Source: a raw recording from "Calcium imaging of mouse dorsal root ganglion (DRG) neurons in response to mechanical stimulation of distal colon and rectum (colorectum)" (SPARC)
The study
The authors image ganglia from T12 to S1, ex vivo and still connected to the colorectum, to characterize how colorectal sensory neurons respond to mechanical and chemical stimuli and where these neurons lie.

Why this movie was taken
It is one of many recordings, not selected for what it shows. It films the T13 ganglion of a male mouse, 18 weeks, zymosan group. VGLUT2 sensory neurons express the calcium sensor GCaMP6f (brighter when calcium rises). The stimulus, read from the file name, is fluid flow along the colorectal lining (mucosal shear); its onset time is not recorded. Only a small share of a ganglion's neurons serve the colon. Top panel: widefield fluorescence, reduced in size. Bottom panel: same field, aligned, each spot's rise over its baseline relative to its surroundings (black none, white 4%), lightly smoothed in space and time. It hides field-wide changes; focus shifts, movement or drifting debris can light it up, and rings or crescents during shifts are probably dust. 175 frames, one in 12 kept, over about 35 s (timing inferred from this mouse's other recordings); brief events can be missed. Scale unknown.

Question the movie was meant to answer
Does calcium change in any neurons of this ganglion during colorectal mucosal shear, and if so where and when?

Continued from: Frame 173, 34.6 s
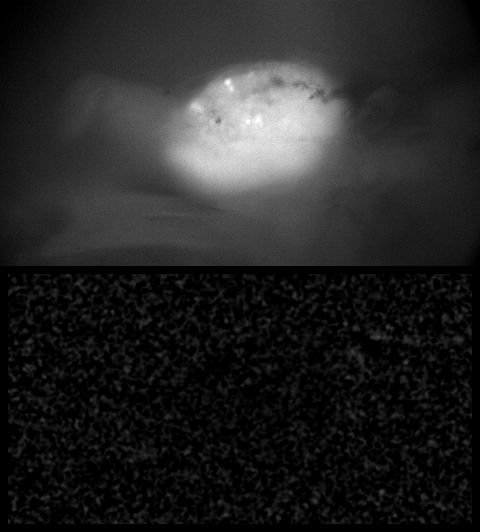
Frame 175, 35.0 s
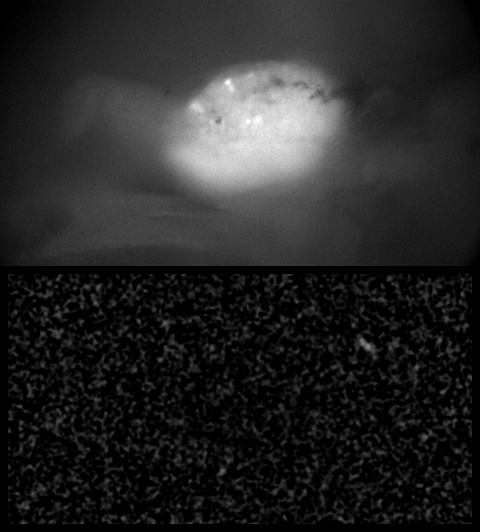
The T13 neurons are still at rest in this last view. No soma inside the ganglion shows a calcium rise above the flicker, and the central cell that responded for about eight seconds has stayed without a clear response for roughly fifteen. The flicker is stronger across the whole field at 35.0 s, probably because smoothing has fewer frames to average at the recording's end. A small weak rise would therefore be harder to see, and the faint speck just below the ganglion's lower margin should not be counted as a response.

Beyond the dark specks, the signal-free patch has largely gone by 34.8 s, and a short oblique streak stands in about the same place at 35.0 s. Axonal calcium could rise that fast, but it would not explain the preceding dark gap with bright borders. A tissue strand swinging back explains both, so the two central responses remain the only likely neuronal events, with their link to shear unproven.

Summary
The T13 ganglion contains somata of sensory neurons, a few of which send axons to the colorectum. Spikes reaching a soma open voltage-gated calcium channels, and GCaMP6f reports the calcium until pumps and buffers clear it. Here two neighbouring central neurons responded, and the rest showed no detectable change. A weak, broad rise began near 1.0 s, peaked near 3.0 s and was gone by about 5.6 s, probably in a deeper, out-of-focus soma. A compact, soma-sized spot some two soma widths away began at 10.7 s, reached nearly 3% by 13 s and its maximum of about 3.5% at 15.5 s. After a last peak at 17.7 s it fell with a time constant near 0.8 s, reaching baseline by about 20 s. This long response with quick decay suggests sustained or repeated spiking that then stopped. No clear response followed through 35.0 s. The recurring streak beyond the dark specks was probably a rocking tissue strand, since it alternated with a patch slightly farther out, and the signal-free patch crossing the ganglion at 26.6 to 28.2 s was probably debris shading the cells.

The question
The movie answers this partly. Calcium clearly rises in one neuron, in the centre of the ganglion a short way from the pair of bright somata, from 10.7 to about 20 s. The 16.3 s frame shows its compact spot, which is absent at 0.0, 6.2, 27.2 and 35.0 s. A second cell beside it rises more weakly around 3.0 s. Other recordings of this ganglion make both credible: rises recur at the same two places in a second shear recording and in two distension recordings. Brief or weak firing could still be missed between kept frames or beneath the pooled glow. Whether shear caused either event is not answered. The onset is unknown, and the delay between the two cells' rises differs between the shear recordings, about 10 s here and about 15 s in the other. They could be afferents sensitive to both shear and distension, a class called muscular-mucosal in lumbosacral ganglia (PMC6513768), or cells firing irregularly on their own. A recording without a stimulus would separate these.

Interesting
1. The compact neuron's signal dips near 14.7 and 17.1 s and rebounds each time. This could mean clustered spiking in a slowly adapting ending or in a spontaneously active neuron. I am confident of the dips, since the unprocessed view shows them too and they do not follow the tissue streak, but less so of their cause. Full-rate imaging with fibre recording and repeated, timed shear would test it.

2. The two responding cells probably lie at different depths. In this ganglion's recordings from another focal layer, the early cell looks sharper (about 10 against 14 units wide) and the later one much broader (about 17 against 8). This makes one cell blurred by focus unlikely. Retrograde labelling from the colorectum would show whether either serves the gut.

3. The brightest somata never respond; each stays within about 1% of its level relative to its surroundings. They may express more sensor, sit in sharper focus, or be damaged with raised resting calcium. I cannot choose among these. High potassium at the end would show whether they can still respond, and a ratiometric calcium dye would measure their resting level.

4. The whole ganglion brightens by about 1.4% between 0.6 and 1.0 s, much more than its surroundings, just as the early cell begins to rise. A small movement or focus change is likeliest. A stimulus-linked tug on the tissue is only a guess, since the flow onset was not recorded; a pressure trace synchronised with the camera would test it.

